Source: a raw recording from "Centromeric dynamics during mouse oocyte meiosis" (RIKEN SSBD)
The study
Confocal time-lapses of mouse oocytes in meiosis, on SUMO, PIAS ligases, Sgo2 and PP2A at centromeres and on centromeric cohesion.

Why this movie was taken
It is one of several recordings, each of one oocyte, of dominant-negative PIAS tethered to kinetochores through a Rec8 fragment and CENP-C. By its name the fragment is non-cleavable (nc) here; other movies in the set use a cleavable one. It was not selected for what it shows and may be uneventful. Left panel: fluorescence, green mNeonGreen on the PIAS(dn)-Rec8f(nc)-CENP-C fusion, magenta H2B-mCherry (chromosomes), as a maximum projection of 10 planes 2.6 µm apart, so depth is lost. Right panel: transmitted light, middle plane only. 0.119 µm per pixel, 30 µm field; 147 frames about 6.02 min apart, 0 to 879 min; one missing frame is black. The stage at the first frame is not recorded, and time zero is not tied to a known event. Whole-field jumps are probably re-centring. Images are smoothed, gamma 0.8, with fixed contrast per channel for this movie alone, so a weak channel may show mostly background; bleaching is uncorrected.

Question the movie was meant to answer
Not stated; presumably, where is the fusion over time, and how do the chromosomes behave during meiosis when it carries the non-cleavable fragment?

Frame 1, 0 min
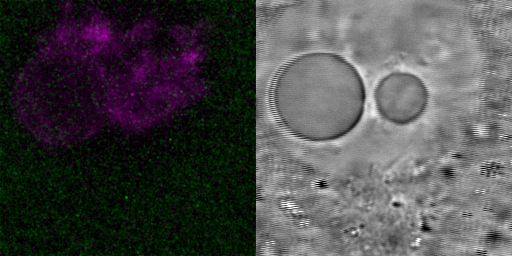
The mouse oocyte is still in prophase I, with its nucleus (germinal vesicle) intact. Transmitted light shows two smooth nucleoli, about 10 and 6 µm across, in clear nucleoplasm beside granular cytoplasm. H2B-mCherry chromatin is decondensed, spread in patches through the nucleus and thinly around the larger nucleolus, with a few denser clumps that may be heterochromatin. No individual bivalents are resolved.

When meiosis resumes, the envelope normally breaks down, bivalents condense and a spindle aligns them. In anaphase I, separase cleaves Rec8 cohesin along chromosome arms so homologues part. Sgo2 recruits PP2A, which keeps pericentromeric Rec8 dephosphorylated and uncleaved, holding sister chromatids together until meiosis II.

The experiment asks whether SUMO ligase activity at centromeres matters to this. The CENP-C part should carry dominant-negative PIAS to kinetochores, where it probably interferes with local SUMOylation. A cleavable Rec8 linker would presumably let separase release PIAS at anaphase, whereas this non-cleavable one should keep it tethered.

The fusion is not yet detectable at centromeres: the mNeonGreen channel shows scattered grains without paired or chromatin-associated foci. It may be scarce, still accumulating or below detection, so this frame cannot show whether tethering works.

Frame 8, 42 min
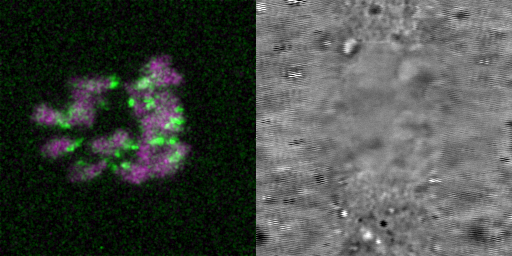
The oocyte has resumed meiosis: its nuclear envelope broke down between 12 and 18 min, and its chromosomes are now entering prometaphase I. At 12 min the nucleus still held its large nucleolus, while the smaller one looked reduced and fainter, either dissolving or leaving the plane. By 18 min both nucleoli and the nuclear outline had gone. CDK1 activation normally drives this step together with condensation, and H2B-mCherry chromatin had gathered by then into a compact cluster, which by 42 min resolves into thick lobes, probably bivalents, around an open centre. This may be an early spindle pushing chromosomes outward, but the spindle is unlabelled.

The fusion is still undetected on the condensed chromatin at 18 min, first appears as faint foci at 24 min, then brightens and multiplies. Many foci lie at lobe ends, as expected for kinetochores of telocentric mouse chromosomes, so tethering now appears to work. In two other oocytes of this set that broke down about an hour later, foci likewise appeared within roughly 6-12 min of breakdown. Their onset therefore follows envelope breakdown rather than time in the recording, which favours release of a fusion previously kept out of the nucleus, or kinetochore loading switched on then; ongoing translation may add to the rise. A weaker haze over chromosome arms could be fusion bound there or bleed-through.

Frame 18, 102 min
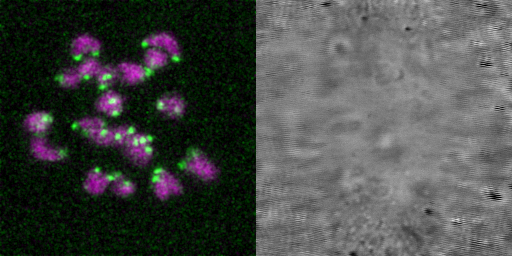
The oocyte is in early prometaphase I, and its bivalents are separating into individual bodies that spread apart. At 42 min many were still massed on one side. From 54 to 72 min several came clear of that mass, some stretched in parallel with a fusion focus at each end, which suggests brief tension between homologous kinetochores. After 84 min the mass dispersed, and the set now spans about 23 µm rather than 18 µm, with no metaphase plate.

Several outer bivalents are curved or rounded, with both foci facing the group's interior and arms outward. Microtubules growing from a central, unlabelled spindle probably push the arms outward while kinetochores stay engaged inside; such bivalents are not yet stretched between poles. In normal mouse oocytes, stable biorientation takes hours, so this does not indicate a fusion effect.

The fusion has resolved into compact foci at bivalent ends, strengthening the case for kinetochore tethering, although a faint arm haze persists.

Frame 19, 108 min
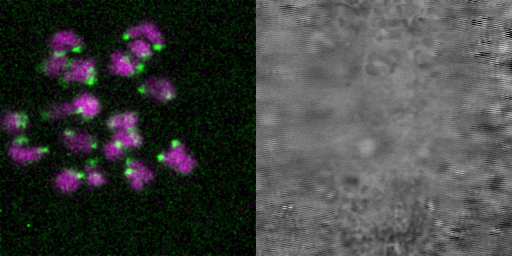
The oocyte is still in early prometaphase I, and the bivalents are rearranging locally rather than congressing. Apart from a shared displacement of 2-3 µm, probably re-centring, most outer bivalents keep their places, and the set still spans about 23 µm with no plate. Several still have both fusion foci facing inward and arms outward, as expected if microtubules from a central spindle push on the arms while engaging the kinetochores.

The inner bivalents move more: the diagonal chain breaks up, leaving a compact cluster and a separate bivalent with a focus at each end, about 3 µm apart. This could be a brief pull from opposite sides, but one frame cannot show stable biorientation. Such turnover fits the initially unstable kinetochore attachments known in normal mouse oocytes, so it is not evidence of a fusion effect.

The fusion remains at bivalent ends. Fewer bright foci resolve centrally, but overlap or a change in depth could explain this, so loss from kinetochores cannot be inferred.

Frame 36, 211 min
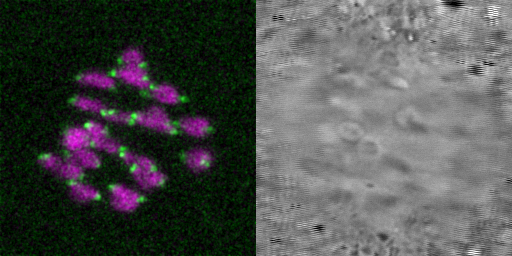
The oocyte has moved into later prometaphase I, and its bivalents have turned onto a shared axis, probably because a bipolar spindle now pulls homologous kinetochores toward opposite poles. Parallel, stretched bivalents appeared first on one side of the group by 144 min, while others still curved around an open centre at 157 min. By 193 min most lay in parallel rows with fusion foci at their ends, replacing the earlier arms-outward arrangement. The spindle itself is not visible, so its bipolarity is inferred from the bivalents; their shared axis then tilts by 211 min, perhaps as the spindle turns.

Orientation has outpaced congression: several bivalents lie end to end along the axis, and there is no metaphase plate. A compact cluster and one rounded bivalent remain less clearly stretched. About three hours after envelope breakdown, this fits normal oocyte timing.

The fusion stays at bivalent ends, supporting continued kinetochore tethering; homologues show no sign of anaphase separation, so non-cleavability remains untested.

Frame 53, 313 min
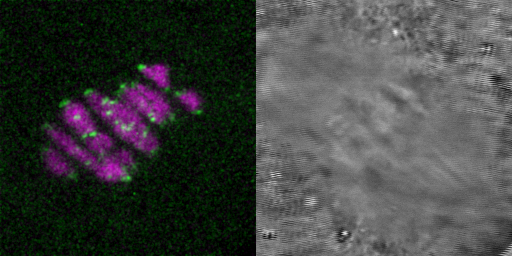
The oocyte is congressing its bivalents toward the spindle equator and is now in late prometaphase I. Most of the gathering came early and fast: between 217 and 229 min the scattered rows drew together along the stretching axis, and the set is now roughly 11 µm deep rather than about 18 µm, while still about 20 µm wide across that axis. The shared axis has also turned further, and faint parallel streaks in transmitted light now follow it, supporting a turning bipolar spindle, though a change in viewing angle could contribute.

Alignment has since progressed slowly. Bivalents reshuffled through 277 and 295 min, and some still lie end to end, with fusion foci between them inside the band. This is therefore not yet a tight metaphase plate, although spindle tilt in the projection could thicken it. Balancing of poleward pulls and arm-pushing forces probably drives the congression. About five hours after envelope breakdown, such incomplete alignment need not reflect the fusion.

The fusion remains at bivalent ends, but its foci have lost roughly a quarter to a third of their contrast since 211 min while H2B-mCherry has stayed almost level. There is no anaphase separation, so the fading is not explained by the known anaphase burst of separase; slow turnover at kinetochores or bleaching is more likely.

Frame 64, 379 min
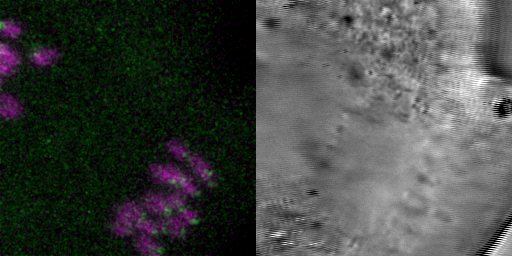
The oocyte has undergone anaphase I: homologues were still paired at 367 min, had parted into two facing rows roughly 8 µm apart by 373 min, and by 379 min form two chromosome groups about 24 µm apart along the former stretching axis, one only partly in view. Such abrupt separation implies APC/C activation and separase cleavage of arm cohesin, followed by spindle elongation.

Before this, the plate tightened and then slackened. At 319 min the band was only about 9 µm deep, with most fusion foci lining its two faces; it then stayed near 10-11 µm as bivalents shifted again, and two kept apart at one end. Since much of that depth is the length of stretched bivalents, most were probably bioriented near the equator and the plate was uneven rather than absent. Oocytes of this set with the cleavable fusion entered anaphase from bands of similar depth. One separated group lies near the cortex, consistent with spindle migration; no polar body is visible yet.

The fusion therefore did not prevent homologue disjunction. Its foci sit at many poleward chromosome ends at 373 min, where kinetochores should lead, and at several at 379 min. Foci also survive the moment of separation in oocytes with the cleavable fusion, so this does not show that the linker resisted separase. They had already faded by about 40% between 211 and 367 min with H2B-mCherry steady; the further dimming at 379 min affects both signals, so depth may contribute. Sister cohesion cannot yet be judged. Onset about six hours after envelope breakdown is somewhat early, but a cleavable-fusion oocyte imaged the same way divided at a similar time.

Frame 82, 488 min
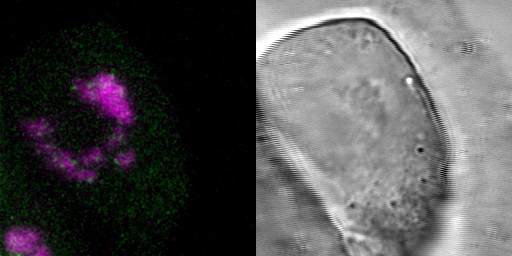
The oocyte has completed its first division asymmetrically: one set of homologues now lies in a small membrane-bounded cell, almost certainly the first polar body, and the recording has followed that set. Cytokinesis was fast. By 385 min, within about 18 min of the last paired bivalents, a deep cleft already set a rounded lobe apart from the egg, and by 391 min a continuous boundary ran between the two cytoplasms, as actomyosin furrowing would produce. The chromosomes had drawn into a compact bar near the lobe's outer cortex. At over 20 µm across in this plane, the cell looks rather large for a polar body.

The polar body chromosomes then loosened instead of staying one mass. They opened into a ring by 397-403 min, split into a cluster and a ring by 415 min, spread into an arc, and now form a dense clump with a beaded chain, probably because the spindle no longer holds them together. Sister separation is not resolvable.

Fusion foci stay clear on these chromosomes to about 476 min and are dimmer but still present at 488 min; loss, bleaching or depth could explain the dimming. They show that some fusion remains tethered almost two hours after anaphase I, but not why, since foci also outlast anaphase in oocytes with the cleavable linker. A second chromosome group entered view just across the boundary at 482 min; it probably belongs to the egg, whose meiosis II cohesion remains unseen.

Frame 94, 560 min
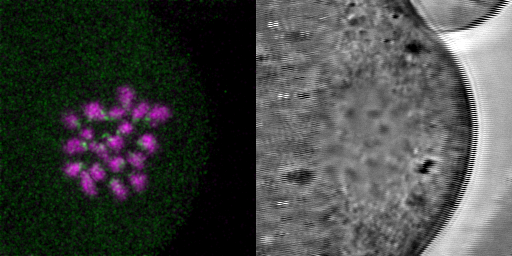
The egg has entered meiosis II with its chromosomes individualised, and the recording now follows it instead of the polar body. The group across the boundary is confirmed as the egg's: only its edge was in view at 488 min, separate bodies were clear by 494-506 min, about two hours after anaphase I, and the set now forms a rosette about 12-14 µm across. In other mouse oocytes prometaphase II, when chromosomes individualise, begins about 80 min after anaphase I and lasts about 70 min (PMC6680117), so this timing is unremarkable. I count roughly 20, as expected if each is a pair of sisters. Sisters have therefore not scattered widely, but a pair stacked along the viewing axis would count as one even if its cohesion were weak. Granules are excluded around the chromosomes, as by a spindle, so this may be prometaphase II or a plate viewed along the spindle axis.

Fusion foci remain, weakly, at many chromosome ends, often facing inward, supporting persistent tethering about three hours after anaphase I. Foci also remain on polar body chromosomes through 524 min. Those chromosomes scattered into smaller groups before leaving view, consistent with weak spindle organisation there.

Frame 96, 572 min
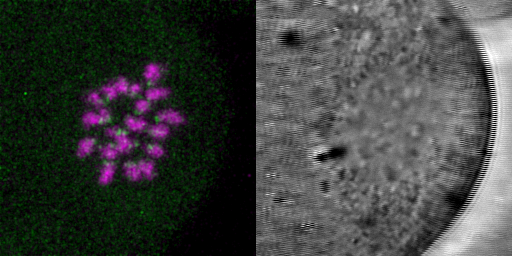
The egg stays in early meiosis II, and its chromosomes make only local adjustments without separating. About 20 bodies can still be counted, each probably a sister pair, so sisters have not scattered more than three hours after anaphase I; members of a pair are not resolved, and two stacked in depth would merge, so the count cannot prove that pericentromeric cohesion is intact. Most of the group's displacement is shared with the cell edge, consistent with re-centring or drift.

Beyond that shift, neighbours change spacing slightly: two bodies at one edge now touch, and several at the opposite edge look more elongated, pointing away from the centre. The rosette keeps a small chromosome-free gap and a span of about 13-14 µm. Spindle microtubules probably hold the kinetochores inward while arms extend outward, with the elongation perhaps reflecting a slight tilt. This fits either prometaphase II or a plate seen end-on, and the projection still cannot decide between them.

Weak fusion foci remain near inner chromosome ends, supporting continued tethering; the slightly fainter look at 572 min is too small to call loss.

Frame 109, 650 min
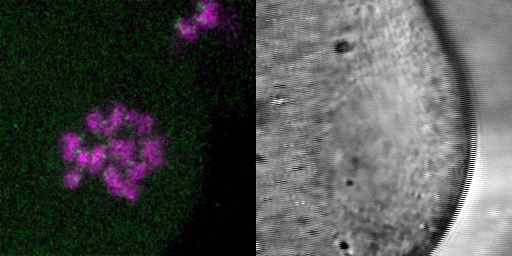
The egg remains in meiosis II without anaphase, but its chromosomes have crowded together and now overlap in projection. About 20 bodies, probably sister pairs, stayed well spaced through 596 min. By 614-626 min they had merged into patches, and the group narrowed slightly from 13-14 to about 12 µm. Some patches are dimmer and blurred, so the spindle has probably turned or tilted, stacking chromosomes in depth; congression could add to this. Faint streaks in the granule-poor cytoplasm beside them, on the side toward the polar body at 638 min, could be spindle fibres. The chromosomes can no longer be counted, but no two sets part, so there is no sign of sister segregation about 4.5 hours after anaphase I, as expected under normal metaphase II arrest.

Polar body chromosomes reappear beyond the egg's edge at 638 min, still carrying fusion foci. Weak foci also persist among the egg's chromosomes, supporting continued tethering in both sets.

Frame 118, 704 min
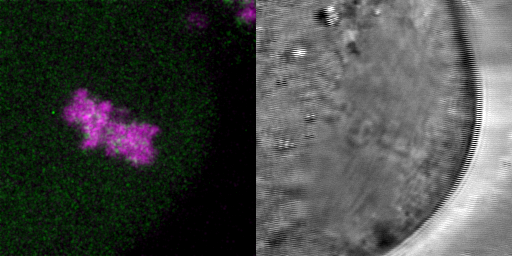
The egg now holds its chromosomes in what looks like a metaphase II plate seen nearly side-on, still without anaphase about 5.5 hours after anaphase I. Between 650 and 686 min the group kept its length of about 12 µm but thinned steadily from about 11.5 to 6 µm; by 704 min the band had also turned in-plane. One dimension shrinking while the other holds is what a tilting disc would give, so the earlier rosette was probably largely a plate viewed along the spindle axis, although further congression may contribute.

Fine streaks in the granule-poor cytoplasm run roughly across the band, as spindle fibres should. This axis lies about parallel to the nearby cortex, the usual orientation of a mouse metaphase II spindle.

No two sets part, so sister cohesion shows no gross failure, though individual sisters are unresolved. Fusion foci persist within the band, including a row crossing it at 698 min, and on polar body chromosomes at the field's edge, so tethering continues in both.

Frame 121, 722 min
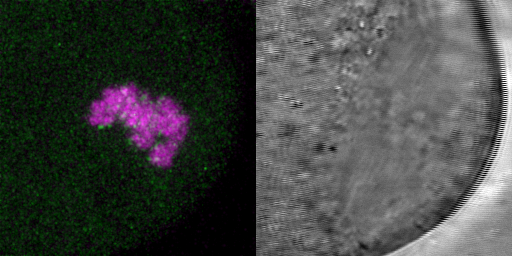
The egg is still in meiosis II without anaphase, about 5.8 hours after anaphase I, but its plate has become less even. The fairly straight band at 704 min has bent into a crescent. One chromosome body projected from the end nearer the cortex at 710 min and stood out as a rod at 716 min. Another stood off the opposite end at 716 min, and by 722 min both ends curve toward the same side, where faint spindle-like streaks continue. The projected band has also broadened a little, from about 6.5 to 8 µm.

At 722 min fusion foci sit on the concave edges of both end lobes, as if kinetochores there are pulled toward one pole. Uneven pulling on peripheral chromosomes could bend the plate this way, but a tilting disc could also look curved and broader in projection.

No two sets part, so there is no gross cohesion failure, although a few separated sisters among the outlying bodies could not be recognised. The fusion remains tethered.

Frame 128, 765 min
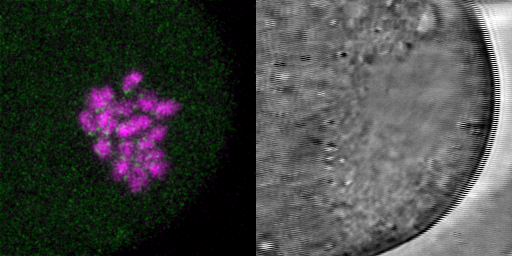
The egg remains in meiosis II without anaphase, about 6.5 hours after anaphase I, and its chromosomes have opened from the crescent into a broad field of separate bodies. The group keeps a long dimension of about 13-14 µm, while its narrow one widens from about 8 to 12 µm, mostly by 747 min. This reverses the narrowing seen before 704 min, so the spindle has probably swung back and shows its plate more face-on; the tilting explanation for the crescent gains weight.

A single steady swing does not explain everything. After 747 min neighbours still rearrange: a rod-like chain about 6 µm long at 753 min breaks up by 759 min, and one body stands apart at 765 min. In other mouse eggs, attachments are stable once metaphase II is reached (PMC6680117), so rocking of the plate in projection is as likely as renewed attachment changes or a loose plate.

I count roughly 18-20 bodies, not the 40 expected of widely separated sisters, so cohesion has not grossly failed, although sisters stacked along the viewing axis would merge. Weak fusion foci persist at many chromosome ends, several facing inward, supporting continued tethering.

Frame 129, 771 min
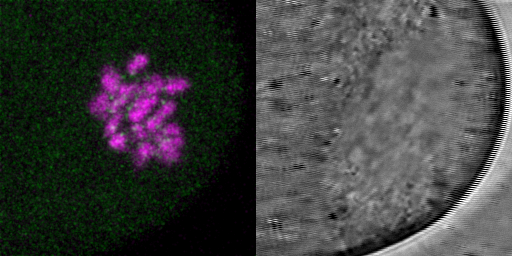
The egg remains in meiosis II, about 6.6 hours after anaphase I, and its chromosomes adjust locally without starting anaphase. The cell edge shares much of the group's displacement, so re-centring or drift probably explains that part, and the group still spans about 13 by 12 µm.

Beyond that, an elongated central body turns by roughly 15° while keeping its length of about 4 µm, and two bodies beside it line up into a parallel rod. Along one side, a second body now lies against the formerly solitary one; a neighbour has probably moved in, although two sisters parting cannot be excluded. Several bodies now share one diagonal, perhaps because the spindle axis is tilting partly into the plane, but one interval cannot establish this.

The overall count looks similar, so cohesion shows no gross failure. Faint fusion foci beside or between chromosomes suggest that tethering continues.

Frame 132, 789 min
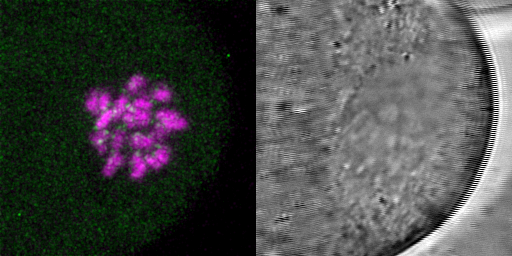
The egg remains in meiosis II without anaphase, about 6.9 hours after anaphase I, and its chromosomes have rearranged into a more even rosette. The body standing off one end at 771 min lies closer to the group by 777 min, and the long dimension shrinks by about 1 µm. The shared diagonal partly persists at 777 min but gives way by 783-789 min to outer bodies pointing outward in several directions, so the partial tilt suggested at 771 min either was brief or reflected chance alignment. This fits kinetochores held inward by spindle microtubules with arms extending outward, in a plate probably seen near end-on. Neighbours still change places in the projection; a rocking plate would do this without any change of attachment, so attachment turnover cannot be inferred.

I count roughly 18-20 bodies, still without two parting sets, so sister cohesion has not grossly failed. Weak fusion foci recur at inner chromosome ends, supporting continued tethering, although their changing visibility is too close to noise to show loading or loss.

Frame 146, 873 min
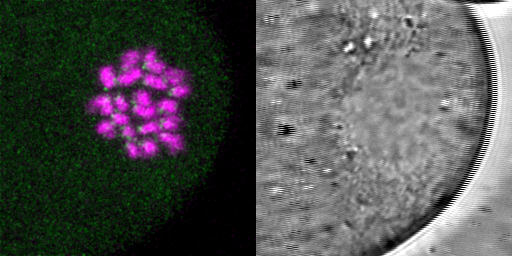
The egg stays in meiosis II without visible anaphase, about 8.4 hours after anaphase I, as expected if cytostatic factor (Emi2) holds APC/C inactive until fertilisation. Its chromosomes keep shifting relative to their neighbours within a group about 12-14 µm across. They crowd and blur at 819 min, then resolve again, probably as the plate rocks in depth. One body stands clear of the edge at 843 min but lies closer to its neighbours by 861 min, so it is probably a peripheral chromosome shifting on the spindle rather than permanently lost.

By 873 min 20 or slightly more bodies are evenly spaced in a rounded, granule-poor zone, which fits a metaphase II plate seen near end-on. Widely scattered sisters should raise the count well above this, but sisters stacked along the viewing axis would merge, so the count tests only gross failure.

Weak fusion foci remain at chromosome ends and between neighbours and have not faded further, so tethering persists. H2B-mCherry has brightened, consistent with continued translation of the marker. Whether sisters could separate normally at anaphase II remains untested.

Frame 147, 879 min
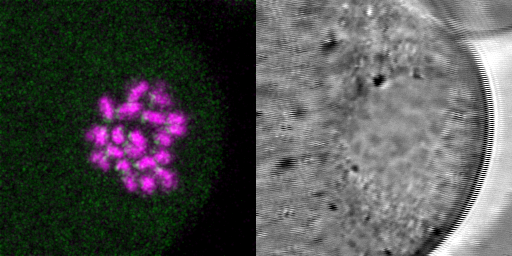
The egg stays in meiosis II through the last frame, about 8.5 hours after anaphase I, with its chromosomes held in nearly the same arrangement. The group moves about 4 µm, but the cell outline shifts the same way, so this is mostly re-centring or drift. Almost every body can be matched between frames, and about 20 remain with no parting sets, consistent with metaphase II arrest.

The small changes lie mainly at one edge. One blurred body sharpens into a rod, its neighbour dims, and a third brightens beside another, probably as the plate rocks slightly in depth rather than by neighbour exchange.

Weak fusion foci still sit at several inward-facing chromosome ends, including the same outer body in both frames, so some tether survives well beyond anaphase I. This does not by itself show that the linker resisted separase, because two oocytes of this set with the cleavable fusion also keep weak foci on their meiosis II chromosomes. Homologues parted and gross sister scattering did not follow, but sister-level cohesion stays unresolved, so neither outcome can be credited to the fusion.

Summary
The oocyte left prophase I when its nuclear envelope broke down between 12 and 18 min. Fusion foci appeared at 24 min and by 102 min marked bivalent ends, as expected for kinetochores. Bivalents spread with arms outward, then stretched along a shared axis by 193-211 min, probably as the unlabelled spindle bi-oriented homologues. They gathered toward the equator by about 229 min, briefly formed a band about 9 µm deep at 319 min, then held an uneven one of 10-11 µm.

Homologues were parting at 373 min and lay about 24 µm apart by 379 min, implying that separase had cleaved arm cohesin. Division was asymmetric and fast: a cleft set off a probable polar body by 385 min, and its chromosomes later scattered. The egg's chromosomes were individualised by 494-506 min and stayed together, about 20 bodies, probably sister pairs. The egg remained in meiosis II to 879 min without anaphase, consistent with normal arrest. Its group narrowed to a band by 686-704 min and broadened again by 747 min, probably as the spindle turned. Fusion foci faded from late prometaphase I but never vanished.

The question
The movie answers the presumed question partly. The fusion was undetected until after envelope breakdown, sat at bivalent ends through meiosis I (102-367 min), and stayed at poleward chromosome ends in anaphase I (373-379 min). Weak foci lasted to 879 min in the egg. This is compatible with a separase-resistant linker but does not prove it: two oocytes with the cleavable fusion also kept foci after anaphase I and weak ones in meiosis II.

Homologues still disjoined (367-379 min), and about 20 bodies in meiosis II (572, 765, 879 min) argue against wholesale sister separation. Individual sisters are unresolved and would merge if stacked in depth, so weaker cohesion loss cannot be excluded. Another oocyte with this fusion had stray chromosome bodies off its meiosis II plate, so this cell may not be typical. Anaphase II was not seen, and these movies include no oocyte without PIAS(dn), so its effect cannot be isolated.

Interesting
1. The first metaphase band tightened and then slackened before anaphase (319, 343, 367 min), with two bivalents apart at one end. Stretched bivalents account for much of its depth, and cleavable-fusion oocytes divided from bands of 8-10 µm, so this may be ordinary; mouse meiosis I is known to tolerate rare misaligned bivalents (PMC3898714). The change is measured, its cause unknown. Follow kinetochores in three dimensions with Mad2 and securin reporters, with and without PIAS(dn).

2. The meiosis II plate went from face-on to nearly side-on and back (572, 704, 765 min). The spindle may pivot while staying roughly parallel to the cortex, or the whole egg may roll. Turning is likely, its source unknown. Label tubulin and a cortical landmark, with finer z-sections, and perturb actin.

3. Fusion foci faded before separase's expected burst: contrast fell by about 40% from 211 to 367 min, with H2B-mCherry and cytoplasmic haze steady, and lower again in meiosis II. Cleavable-fusion oocytes faded at least as much before anaphase. Kinetochore turnover or bleaching of bound fusion is therefore likelier than cleavage for this part. The fading is clear, its mechanism not. Measure it against a stable kinetochore marker, with sparser imaging and photobleaching recovery.

